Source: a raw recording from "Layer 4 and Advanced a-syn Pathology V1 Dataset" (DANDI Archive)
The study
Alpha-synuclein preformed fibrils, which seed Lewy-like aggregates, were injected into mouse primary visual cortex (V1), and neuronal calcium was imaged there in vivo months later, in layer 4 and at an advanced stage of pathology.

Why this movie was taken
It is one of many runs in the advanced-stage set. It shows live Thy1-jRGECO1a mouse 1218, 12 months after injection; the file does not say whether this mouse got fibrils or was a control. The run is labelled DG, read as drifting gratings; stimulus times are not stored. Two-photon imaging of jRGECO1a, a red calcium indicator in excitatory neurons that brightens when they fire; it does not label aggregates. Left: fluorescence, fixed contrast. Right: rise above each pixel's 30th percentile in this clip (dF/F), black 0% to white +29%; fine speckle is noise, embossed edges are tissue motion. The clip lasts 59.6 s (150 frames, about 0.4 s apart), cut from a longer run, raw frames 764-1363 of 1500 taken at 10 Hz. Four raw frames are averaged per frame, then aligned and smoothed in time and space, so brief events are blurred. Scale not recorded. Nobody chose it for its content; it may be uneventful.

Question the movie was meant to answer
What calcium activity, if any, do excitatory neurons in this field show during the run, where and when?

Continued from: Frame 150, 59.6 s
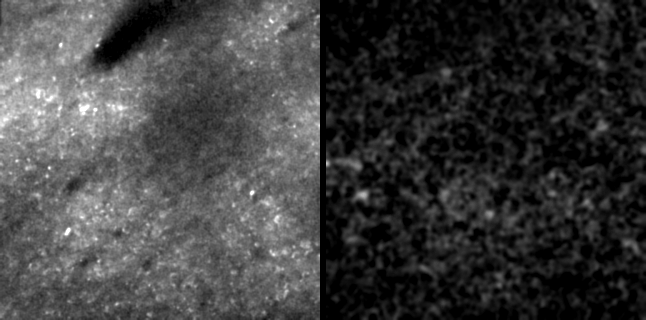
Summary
Excitatory neurons in V1 admit calcium when they fire; jRGECO1a binds it and brightens, and the signal fades as the cells clear it. Over 59.6 s the network showed sparse, staggered transients rather than sustained firing, most lasting about 1 s. The soma-sized cell near the lower right edge was active at 0 s and again near 2.4, 4.4, 20.0, 27.2 and probably 36.0 s. The most synchronous round ran from 26.4 to 27.2 s, with another at 45.2 s. A cell or dendrite below the dim centre then stayed high for nearly 2 s around its 30.4 s peak, probably through repeated spikes. Lower-left sites and two neighbouring bottom-edge sites recurred until 56.0 s, and a few sites were still raised at 59.6 s.

Signal in the neuropil also rose broadly and fell, with deep troughs near 9.6, 18.4, 25.2, 35.2, 41.2, 46.0 and 49.6 s. Static bright puncta kept their contrast through nearly all of these, so shared calcium changes in axons and dendrites are likelier than dimming or focal shifts. The exception is 46.0 s, when the tissue visibly moved. The field also dims by about 4% over the clip. Troughs came 2–5 s apart, too irregularly for the early hint of a 4-s rhythm.

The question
Partly answered. Excitatory neurons or their processes produce compact, brief calcium transients throughout the run, scattered across the field and often recurring at lower left, the bottom edge and the right side. Clear examples are the soma-sized cell at 0.0 and 20.0 s, the upper right and bottom sites at 26.0 s, the site left of the dim centre at 39.6 s, and the lower-left cell at 48.0 s. Few sites can be identified as cell bodies. The field-wide swings are probably largely neuropil, where stimulus-independent activity is known to be coherent over at least 200 µm (PMC5519560). A spontaneous run from the same mouse shows swings of similar size and a similar number of compact events, so neither need be driven by gratings. Without stimulus times or treatment identity, the movie shows neither visual tuning nor any effect of pathology.

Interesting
1. Compact firing only loosely follows neuropil: sites are somewhat commoner when it is raised, as at 26.8 and 45.2 s, yet some peak or persist as it falls (14.4, 34.4, 48.0 s). Local output may combine shared input with private drive. I am moderately sure of the separation, less of its cause. Motion-corrected volumetric imaging with a calcium-insensitive marker would test it.

2. Some sites recur while most light only once. The lower-left cell (45.2, 47.2, 52.0, weakly 56.0 s) could be a bursting or strongly driven cell; hyperexcitability is only one possibility. I am fairly sure of the recurrence. Tracking it across the full run, with stimulus times and matched controls, would separate tuning from spontaneous firing.

3. Bright puncta persist from 0.0 to 59.6 s, mostly without matching transients. They could be lysosomal sensor, reported in Thy1-jRGECO1a lines (PMC6181368) and LAMP1-positive after viral expression (PMC4846379), or lipofuscin in an aged brain; they are not evidence of aggregates. I am sure they persist, unsure what they are. Spectral imaging, sensor-negative littermates and staining for LAMP1 and phosphorylated alpha-synuclein would help.

